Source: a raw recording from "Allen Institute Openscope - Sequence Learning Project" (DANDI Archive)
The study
Head-fixed mice on a running wheel passively watch three 2 s greyscale natural movie clips (A, B, C) while two-photon microscopy images four visual cortical areas at two depths each. Random-order sessions come before and after training on a fixed A-B-C sequence. The project asks whether cortical neurons come to predict a learned sequence, and whether this is common to several areas.

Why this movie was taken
One of many recordings, not chosen for its content; a random-order session with no earlier training on record, 66 min in. Awake female mouse 688425, 142 days old, Cux2-CreERT2;Camk2a-tTA;Ai93: GCaMP6f in upper-layer excitatory neurons brightens when a cell fires. Lateromedial visual cortex (LM), 275 µm deep. Left: fluorescence. Right: dF/F against each pixel's median in this clip, 0 to +128%; brief rises show best, sustained signal is hidden. Flickering speckle is noise. Pixel 1.16 µm; 142 frames, 0-59.32 s, about 0.42 s apart, each averaging 4 raw frames; motion-corrected, smoothed. Back-to-back 2 s stimuli (g = grey screen), from -1.2 s, then every 2 s from 0.8 s: g, g C A g A B A A C A g A g C g C C A A B C B g C C A B C A g. Running speed 0-1 cm/s.

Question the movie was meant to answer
Which cells change in brightness, when, and is there any consistent relation to the clips or grey screen?

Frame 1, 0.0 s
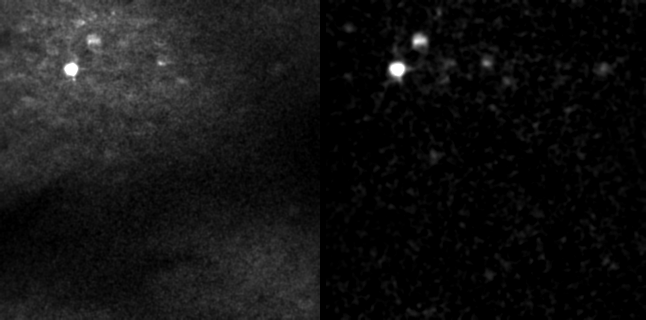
This is a plane of living lateromedial visual cortex, 275 µm down, where excitatory pyramidal neurons of the upper layers carry GCaMP6f. When such a cell fires, calcium enters through voltage-gated channels and binds the sensor. Fluorescence rises within tens to hundreds of milliseconds, then fades over roughly a second as calcium is cleared, so each flash is a slowed, smoothed trace of a spike burst. LM receives much of its drive from primary visual cortex, and its cells, like those of other visual areas, usually respond sparsely and selectively. The random-order clips will probe whether particular cells follow A, B, C or grey; with no prior training on record, no learned sequence should be expected.

Now, during grey screen, the population is mostly quiet but not silent. One neuron is strongly active, its soma saturating the dF/F scale and short processes, probably proximal dendrites, faintly lit around it. A neighbour is moderately elevated, and a few weaker spots may be other somata or dendrites. With no clip showing, this activity is probably spontaneous or left over from earlier input; one frame cannot say whether it is rising or decaying. The dark band crossing the tissue is probably the shadow of an overlying vessel, so silence there is less informative.

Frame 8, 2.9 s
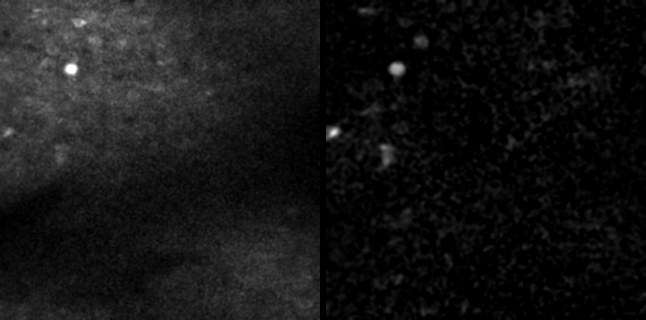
The population is cycling through small, unsynchronised bursts under grey screen, so ongoing activity here does not need a clip. The brightest neuron was already past its peak: its dF/F falls, with a small rebound near 2 s, but is still clearly raised after almost 3 s. That is slow for one brief GCaMP6f transient, so it is probably still firing at a declining rate or clearing a large calcium load. Its neighbour dims, flares again at about 1.3 s and nearly fades by 2.5 s, consistent with a second burst. The signal's outline shifts between flares, so two abutting cells may contribute. A weaker cell nearer the vascular shadow brightens at 0.4 s and again at 2.1 s.

Clip C began at about 2.8 s, and a cell at the edge of the field and a patch near the shadow are now lit. The edge cell was already faintly rising at 2.5 s, before C, so its activity probably began spontaneously. The patch is new, but one frame at onset cannot tie it to C.

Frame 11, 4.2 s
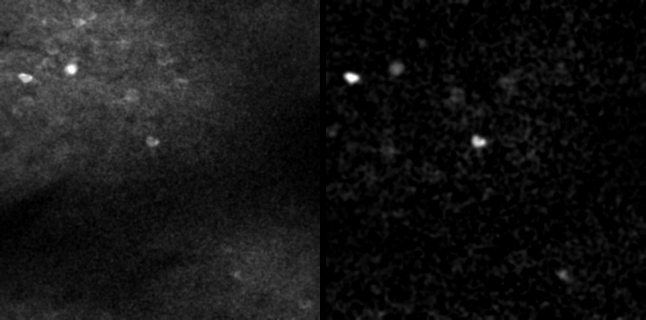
Clip C is now playing, and the active set turns over: the cells already firing wind down while a few others start well into the clip. The edge cell fades almost to baseline by 4.2 s, as after a finished burst. The patch near the shadow is gone by 3.4 s, so it was a small, brief event or noise and not a sustained response to C.

A cell beside the brightest neuron is faint at 3.4 s, lost at 3.8 s, then saturates dF/F at 4.2 s. A second, nearer mid-field, builds from 3.8 s, and a weaker one lights beyond the shadow. Visual drive reaches LM within about 0.1 s, so firing 1 s or more into C would suit a particular scene in the clip, but chance co-activity fits too; later C presentations can test this.

The brightest neuron keeps fading in dF/F yet stays bright and evenly filled in raw fluorescence. GCaMP filling its nucleus, known to slow signals, could also explain its long decay.

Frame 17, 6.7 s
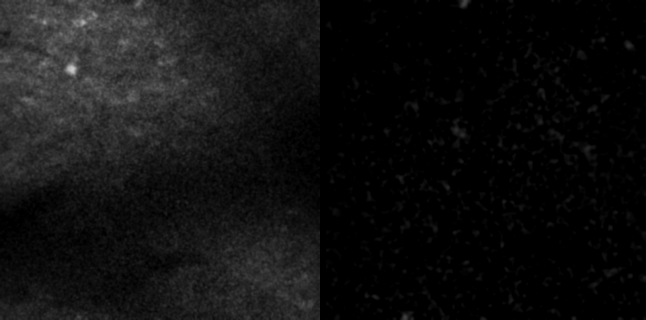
The population passes through a brief spell of fuller activity across the C-to-A change, then falls nearly silent late in A. Most recruitment precedes A, which began at about 4.8 s. At 4.6 s, the cell beside the brightest neuron still saturates while at least two more somata above it light up, so these bursts belong to late C or to spontaneous firing. They fade over about a second, as expected when spiking stops and calcium is cleared.

The best candidate for A is a ring-shaped soma, its sensor excluded from the nucleus: it peaks at 5.5 s and is almost gone by 6.3 s. It was already faintly raised during C, however, so A may only have boosted it. At 6.7 s little remains beyond a fading cell at the field's edge; a field-wide dimming, perhaps from focus or neuropil, may exaggerate the quiet.

The brightest neuron's dF/F is near zero, but this is measured against the cell's own median over the clip, and its raw fluorescence is still falling. It is therefore probably still clearing calcium more than 6 s after its burst, far slower than its neighbours, which again suggests GCaMP overload or declining firing.

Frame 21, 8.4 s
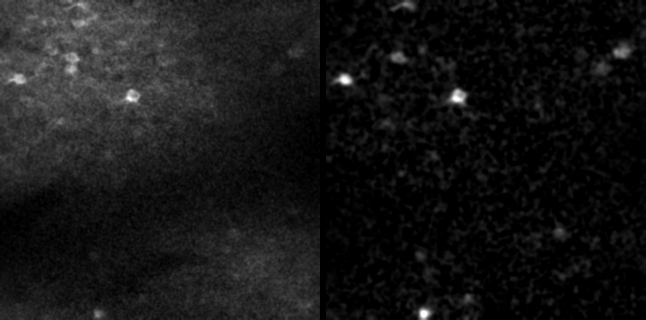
Several pyramidal neurons become active together after clip A gives way to grey at about 6.8 s, so the lull late in A ends without a new movie to drive them. A cell at the far edge of the field, beyond the vascular shadow, is faint at 7.2 s, bright by 7.6 s and still strong at 8.4 s, and another on the opposite side of the shadow lights by 7.6 s. The far-edge cell had also flared, more weakly, in the previous grey at 2.1 s. Their timing would suit a response to A ending, but spontaneous firing fits too; the later A-to-grey changes can test this.

A second step comes at 8.4 s: a cell at the near edge, which had flared and dimmed, and a mid-field neuron with a ring-like soma both saturate dF/F. This is 1.6 s into an unchanging screen, so it is probably ongoing network activity, and a random order gives no basis for anticipating the next A. The brightest neuron does not join in: its raw fluorescence only levels off after its long decline, while a ring-shaped cell touching it lights up briefly.

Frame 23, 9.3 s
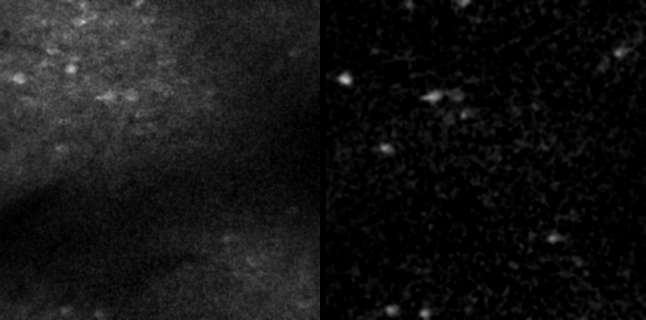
The active set turns over again as grey gives way to clip A at about 8.8 s. The mid-field ring-like neuron, saturating at 8.4 s, falls sharply by 8.8 s and is faint at 9.3 s, the fast decay expected of GCaMP6f after a brief burst. The active cell at the field's edge holds its signal until 8.8 s and then declines, so neither cell's burst was started by A.

By 9.3 s, about half a second into A, an elongated cell beside the mid-field neuron lights up, with others nearer the shadow and at the near edge. This delay suits visual drive, but the cell nearest the shadow was already faintly raised at 8.8 s. The elongated cell tapers to one side, so it is probably a soma with the start of a dendrite. The tissue holds its position and the ring-shaped cell touching the brightest neuron fades at an ordinary rate, so these are probably different cells firing and not a brain shift. The elongated cell was dark in the first A, so these remain weak candidates for A.

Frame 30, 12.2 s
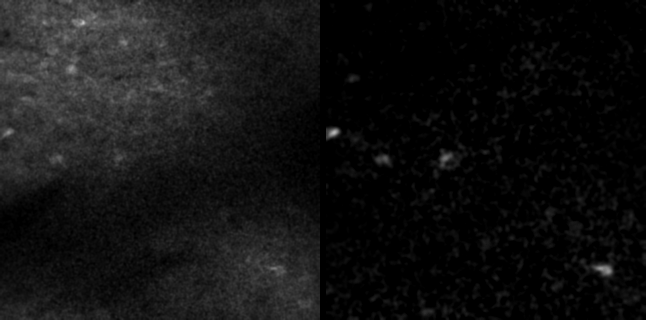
The population hands activity from one small set of neurons to another, with no field-wide response to clip A giving way to B at about 10.8 s. Most of the A candidates fade by 9.7 s. The elongated cell outlasts them but is faint by 10.1 s, so activity thins in the second half of A, as it did the first time; two presentations cannot separate this from chance.

The strongest new burst is a soma bordering the vascular shadow, already rising at 10.5 s, peaking at 10.9 s and then decaying. It is at its peak only about 0.1 s after B begins, so its firing started late in A. A smaller neighbour flares at 10.1 s, before B, dims, then peaks again at 11.4 s, suggesting two bursts.

The field's edge cell that burst around the start of C at 2.9 s climbs again through B, from about 11 s to a peak at 12.2 s, 1.4 s into the clip. By then a mid-field ring-like soma and a cell beyond the shadow are also active. Their timing suits later scenes of B, but only repeats can separate that from spontaneous firing.

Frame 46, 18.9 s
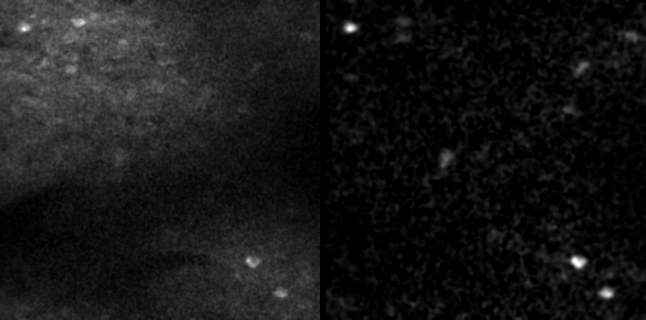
The population keeps rotating through small active sets as A plays twice, then C, then A again, and the repeated A gives a direct test that most cells fail. At 13.5 s, about 0.7 s into the first A, the mid-field ring-like neuron is still lit from late B, and a row of faint spots, perhaps one dendrite or several cells, marks the shadow's border. At 15.6 s, about 0.8 s into the second A, both are gone. A soma that flares late in the first A is nearly decayed, so most cells are not locked to that scene.

The strongest burst comes late in the second A: three somata on both sides of the shadow are bright by 16.8 s, at C's onset and too early for C to have driven them. One beyond the shadow fades by 17.7 s and is bright again at 18.9 s.

A corner neuron appears at 17.7 s, 0.9 s into C, saturates by 18.1 s and remains bright at 18.9 s. It had also fired late in the first C, at 4.6 s, making it the best C candidate so far, though its latency differs. A ring-like soma beyond the shadow saturates at 18.1 s too, so A's latest start at about 18.8 s cannot explain it.

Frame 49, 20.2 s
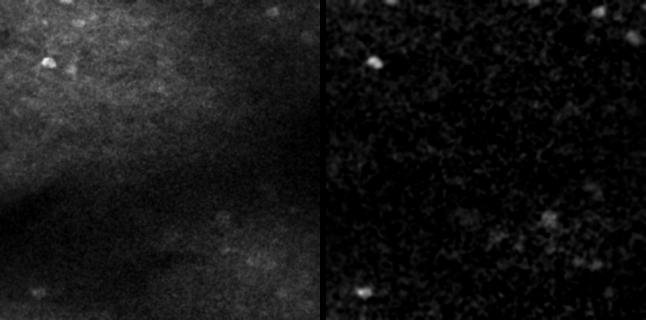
The population replaces its active set within clip A, which began at about 18.8 s. The corner neuron falls from strong to faint dF/F by 19.4 s, and the two strong cells beyond the vascular shadow decay more gradually, reaching near baseline by 20.2 s. This suggests their bursts ended around the C-to-A change, with calcium then being cleared. The corner cell therefore remains a C candidate, but the next C must test it.

A cell at the field's edge peaks at 19.4 s and then fades. It was already faintly raised at 18.9 s, so A may have boosted rather than started it. A broad, dim patch beyond the shadow appears by 19.4 s and persists, perhaps an out-of-focus soma or neuropil.

At 20.2 s, 1.4 s into A, one neuron flares strongly where dF/F had been near baseline, while another beside the shadow grows from a faint signal at 19.8 s. These late bursts weaken the earlier suggestion that activity thins late in A.

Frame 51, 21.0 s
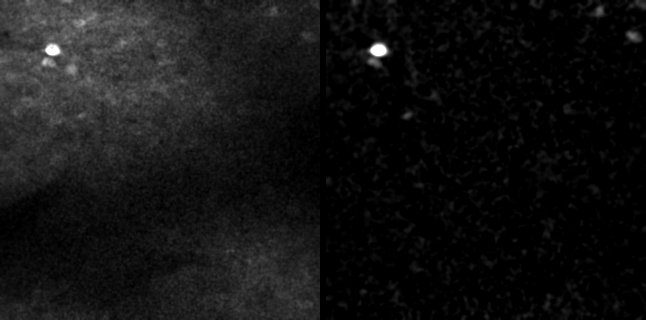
The population moves from one active cell to its immediate neighbour as A ends and grey begins at about 20.8 s. The neuron that flared at 20.2 s fades gradually, while a soma touching it is already rising at 20.6 s, still in A, and saturates dF/F by 21.0 s. Both are visible at once, so these are two separate cells and not one displaced by tissue movement. The newcomer's burst therefore began before the screen went grey and is not simply a response to A ending, although firing continuing into grey could have added to the peak. Shared input or chance could explain neighbouring cells firing in turn.

A small mid-field soma flares at 20.6 s and is faint by 21.0 s, a short burst 1.8 s into A. The same soma burst at 16.4-16.8 s, 1.6-2.0 s into an earlier A, so a late scene of A may drive it, though not on every showing. Beyond the vascular shadow, the cell near the field's edge drops almost to baseline within one frame, and the dim patch also disappears. Such quick, shared loss fits bursts ending, but a slight focus shift may contribute.

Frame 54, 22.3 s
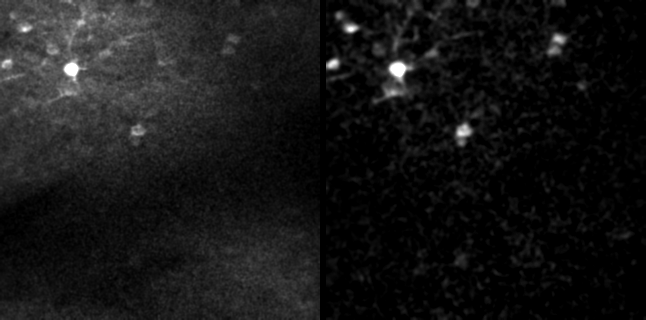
The population moves from one dominant neuron to a wider active set, all within grey. The brightest neuron starts a genuine burst soon after the clip ends: between 0.2 and 0.7 s into grey its raw fluorescence rises sharply and its dendrites light up, while neighbouring structures stay steady. Calcium rising in soma and dendrites together points to spiking, not refocusing. dF/F shows only a weak rim at 21.5 s because the cell is compared with its own high median, and it saturates by 22.3 s. The soma that peaked at 21.0 s meanwhile decays stepwise to a faint signal, as calcium clears after its burst ends.

Two corner somata brighten by 21.9 s, one of them the C candidate, so that cell does not need C to fire. A mid-field neuron, an edge cell and a distant pair follow at 22.3 s. This recalls the late-grey rise at 8.4 s, but strong activity beyond the vascular shadow does not recur and the brightest neuron did not burst then, so a response to A ending is possible for single cells but not shared by the same set. Shared spontaneous input could also explain the synchrony.

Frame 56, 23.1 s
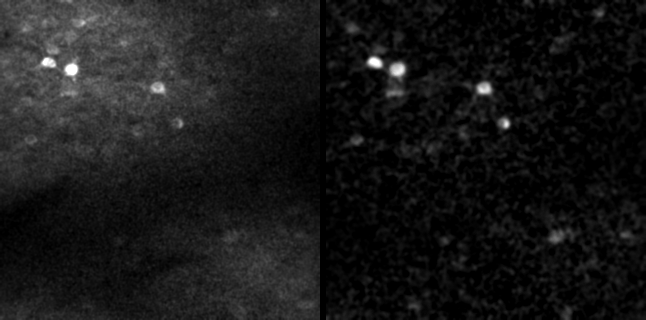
The population exchanges its active set as grey gives way to clip A at about 22.8 s. The late-grey burst was already winding down at 22.7 s: the corner and edge somata dim, and the brightest neuron's dendrites fade before its soma has declined much. That order fits calcium clearing faster from thin processes. The mid-field neuron that peaked in grey is dimming too and falls about threefold more by 23.1 s, as quickly as other cells here after a short burst.

By 23.1 s, about 0.3 s into A, the cell beside the brightest neuron saturates dF/F and two mid-field somata light up. This delay suits visual drive, yet one of the pair was already faintly raised at 22.7 s. The saturating cell is the neuron that flared at 20.2 s, 1.4 s into the previous A, and not the one that burst in the first C. It has now fired in two successive A clips, at different latencies, which makes it the best A candidate so far. Beyond the vascular shadow, weak signals that began before A persist in part.

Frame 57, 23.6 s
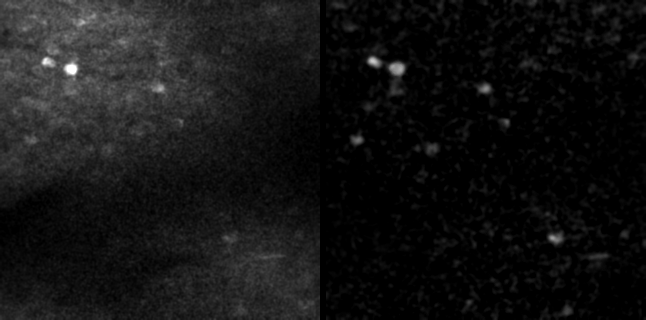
The group that lit up just after A began has already stopped bursting, so its activity was brief and not sustained by the clip. By 23.6 s, about 0.8 s into A, the two mid-field somata have lost half to two-thirds of their dF/F and the cell beside the brightest neuron no longer saturates, as expected when GCaMP6f reports calcium being cleared. The brightest neuron loses less than a third of its dF/F over the same interval and stays very bright in raw fluorescence, in keeping with its earlier slow decay and the suspected GCaMP overload.

Little replaces them: a faint mid-field soma emerges, the near-edge cell strengthens slightly, and a cell beyond the vascular shadow, already raised before A, persists. A thin streak beyond the shadow could be a neurite, but one frame cannot exclude a brief motion effect. A short early response to A remains possible, but it needs to repeat.

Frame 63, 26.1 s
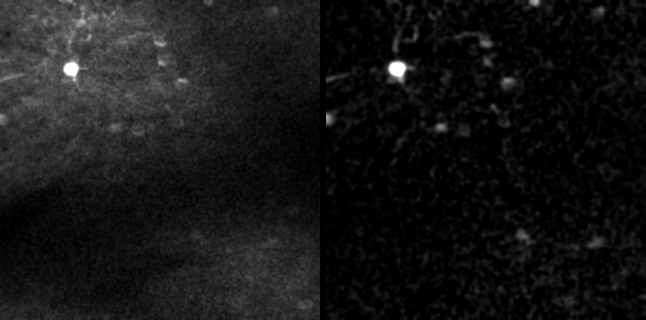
The population falls nearly silent as clip A ends, then several neurons burst during the grey screen that begins at about 24.8 s. One near-edge neuron flares at 24.0 s and fades, and the cell beside the brightest neuron decays almost to baseline by 24.8 s. By 25.2 s, three somata in a row and an edge cell are active. This 0.4 s delay suits a response to A ending, but spontaneous firing fits too.

The brightest neuron follows, jumping to saturation by 25.7 s, 0.9 s into grey, as its dendrites begin to light. They peak at 26.1 s in both raw fluorescence and dF/F. Back-propagating spikes are known to open dendritic calcium channels, so this is probably a strong burst, hard to explain by refocusing. It also began to burst within 0.7 s of the previous grey and was active during grey at 0 s, so it is the best grey candidate so far. The grey after the first A at 6.8 s did not clearly evoke it, so the link is not invariable.

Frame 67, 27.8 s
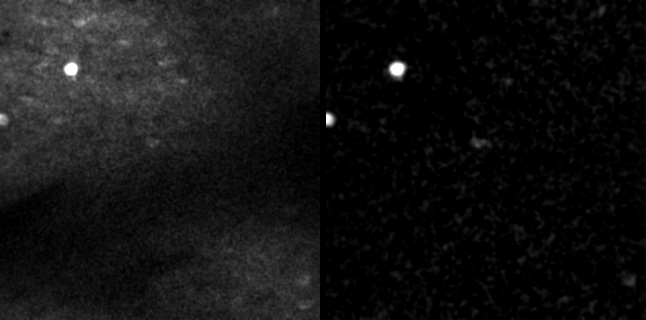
The population winds down its late-grey burst as clip C begins at about 26.8 s, and only a few cells replace it. Two somata in the row peak together at 26.5 s, still in grey, then fade to near baseline by 27.3 s, as in brief bursts followed by calcium clearance.

The brightest neuron's dendrites are nearly gone by 26.9 s while its soma still saturates dF/F at 27.8 s. Thin processes clear calcium faster than a large soma, so firing has probably slowed. The lingering soma need not mean a response to C.

A soma in the far corner beyond the shadow brightens at 27.3 s, 0.5 s into C, and fades by 27.8 s. The near-edge cell, already active in grey, dips at 26.9 s and saturates by 27.8 s, so it probably bursts again during C. The weak mid-field patch at 27.8 s lies on the soma that fired 1.0-1.4 s into the first C, and it appears at the same latency, so it becomes a C candidate. These timings suit visual drive, and two consecutive C presentations from 30.8 s can test them.

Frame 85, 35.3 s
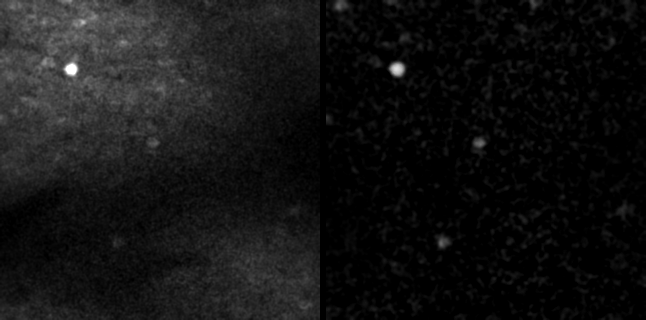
The population bursts again in grey, then a few cells answer two successive C clips, the second more weakly. The brightest neuron still saturates dF/F at 29.0 s, just after grey begins at about 28.8 s, but its dendrites are barely lit. By 29.4 s they glow, and by 30.3 s they show across much of the surrounding tissue, so it has fired a fresh burst beginning about 0.6 s into grey. This is its third consecutive grey burst, all starting within 1 s, strengthening the grey link. Dendritic calcium is gone by 31.6 s, while the soma only drops below saturation by 35.3 s, again suggesting slow clearance or GCaMP overload.

The near-edge cell brightens again 0.8-1.2 s into the first C and the mid-field soma at 1.2 s, both close to their earlier C latencies. In the second C the near-edge cell is weak at about 1 s, and the mid-field soma stays faint until it jumps at 34.9 s, just after A begins, too soon to credit A. The far-corner C candidate is only faint; the brighter cell beyond the shadow is a different one, already active in grey at 30.3 s. C drive is therefore likely but variable, or adapts with repetition.

Another soma appears within the vascular shadow at the C-to-A change.

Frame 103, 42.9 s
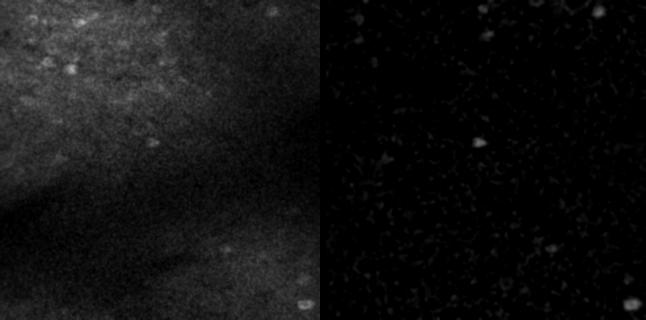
The population stays sparse through A, A, B and C, but several cells now repeat earlier firing. The brightest neuron's dF/F declines from 35.3 s and is no longer evident by 41.7 s. No new dendritic burst is seen during these clips, which fits its grey-linked bursts.

The cell beside the brightest neuron saturates at 38.3 s, 1.5 s into the second A, matching its flare 1.4 s into A at 20.2 s. The soma above saturates at 38.7-39.1 s; it was rising from 37.9 s, so B, which began at about 38.8 s, did not initiate it. As they fade, a soma bordering the shadow lights at 39.5 s, 0.7 s into B, and peaks at 40.0 s. The field's edge cell that climbed during the first B peaks with it, 1.2 s into the clip, so the pair become B candidates, although the border soma had been dark in that B.

The mid-field soma returns at 41.7 s and peaks at 42.1 s, 1.3 s into C, as in three of the four earlier C-linked bursts, so a response to that scene is likely. The far-corner C candidate fires at 41.2-41.7 s, 0.4-0.9 s into C, as it did once before. Its ring-like neighbour is strongest around 42.9 s, rising too soon after B's onset to credit B.

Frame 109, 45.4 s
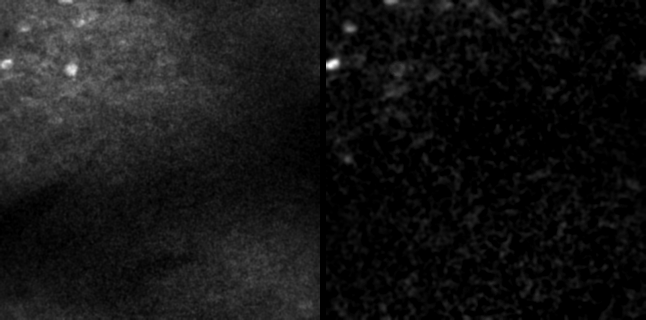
Clip B, which began at about 42.8 s, recruits the same two cells as the previous B. The soma bordering the vascular shadow is dark at 42.9 s, lit by 43.3 s, saturating dF/F at 43.8 s, then fading almost to baseline by 45.0 s. It is the cell that fired 0.7-1.2 s into the last B, and here it begins 0.1 to 0.5 s into the clip. The field's edge cell peaks with it at 43.8 s, as it has in every B so far, more weakly. Repeated firing at about 1 s into B, with quick decay each time, suits visual drive by a particular scene. The far-corner ring-like neuron winds down.

Grey begins at about 44.8 s. A corner neuron that peaks at 45.0 s was already faint at 44.6 s, so grey did not start it. A second edge cell saturates by 45.4 s. The brightest neuron bursts again, 0.6 s into grey: its raw fluorescence jumps by about half in one frame while neighbouring structures hold steady, so this is calcium entry and not refocusing. The burst is smaller than before, with hardly any dendritic signal, and dF/F shows only a rim because the cell is compared with its own high median.

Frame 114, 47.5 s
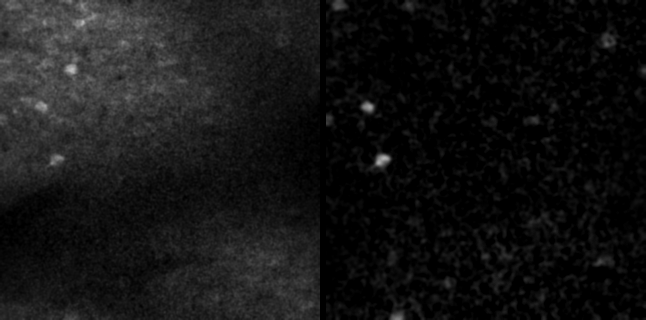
The brightest neuron's fourth recorded grey burst decays slowly through the rest of the screen, so the grey link holds, more weakly. After its step at 45.4 s its raw fluorescence declines with a half-time of about 3 s, its usual slow course, and is still raised when clip C begins at about 46.8 s. Its dendrites light at most faintly, so it probably fired fewer spikes than in the three earlier bursts. Other cells fire alongside: one edge cell saturates until 46.3 s, while the soma above it dims slightly, then flares at 46.3 s, probably a second burst. Both fade over about a second as calcium clears.

A soma between the brightest neuron and the shadow appears at 47.1 s, 0.3 s into C, and strengthens by 47.5 s, when another bordering the shadow jumps from barely visible to strong. The near-edge C candidate is also beginning to rise, 0.7 s into the clip. These delays suit visual drive, and the next C, at 48.8 s, tests them directly. A cell at the edge beyond the shadow was already rising at 46.7 s, so C did not start it. The far-corner C candidate shows no clear burst yet.

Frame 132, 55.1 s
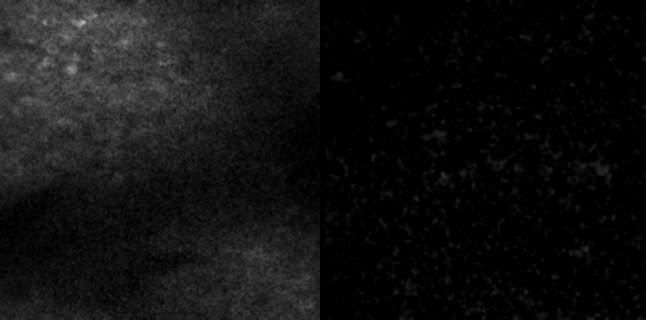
The population repeats part of its C response, cycles through late A and B, then falls nearly silent as the next C begins at about 54.8 s. Both new C candidates fire in the second C: the soma above the shadow and the one bordering it peak at 49.2 s, 0.4 s in, close to their 0.3-0.7 s in the first. The near-edge cell saturates 1.6 s into the first C and again 0.8 s into the second. By 50.1 s a touching neighbour has replaced the border cell. The mid-field and far-corner C candidates stay silent in both, so no one cell answers every C.

Late in A, at 52.6 s, a far-corner soma saturates. It is not the far-corner C candidate but a neighbour about 30 µm away, which also burst 1.6-1.9 s into A at 16.4 and 38.7 s.

In B, the shadow-border candidate is faint at 53.4 s and strong at 53.9 s, 1.1 s in, at the same position as in the two previous B clips. The edge cell brightens weakly with it. Three successive B responses at this latency support visual drive. A thin neurite beyond the shadow also lights in raw fluorescence, so calcium probably rose in a process whose soma lies outside the plane. By 55.1 s nearly all signals are gone, as calcium clears; slight field-wide dimming may exaggerate this.

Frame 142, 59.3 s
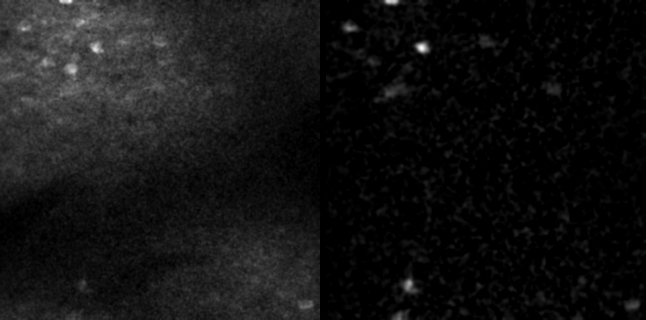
The population comes out of its lull and again recruits cells at familiar moments through C, A and grey. The far-corner C candidate lights at 55.5 s, 0.7 s into C, its third C burst at 0.4-0.9 s. A soma on the dim side of the field follows at 56.0 s, saturates dF/F at 56.4 s and is faint by 57.2 s, a brief burst followed by calcium clearance.

A different corner soma, the ring-like one, saturates at 57.6-58.1 s, about 0.8 s into A, then decays. The cell beside the brightest neuron fires 1.3-1.7 s into A, close to its timing in two earlier A clips, and the soma above it rises late in A, as at 38.7 s, and is still strong at 59.3 s.

Grey begins at about 58.8 s, and new somata light on both sides of the shadow. By 59.3 s the brightest neuron's raw fluorescence has jumped by about a third, a fifth grey-linked rise within 0.5 s of onset, though the clip ends before its peak. Overall, bursts are sparse and many straddle stimulus changes, but a few cells return to one clip or to grey onset more often than a random rotation would suggest.

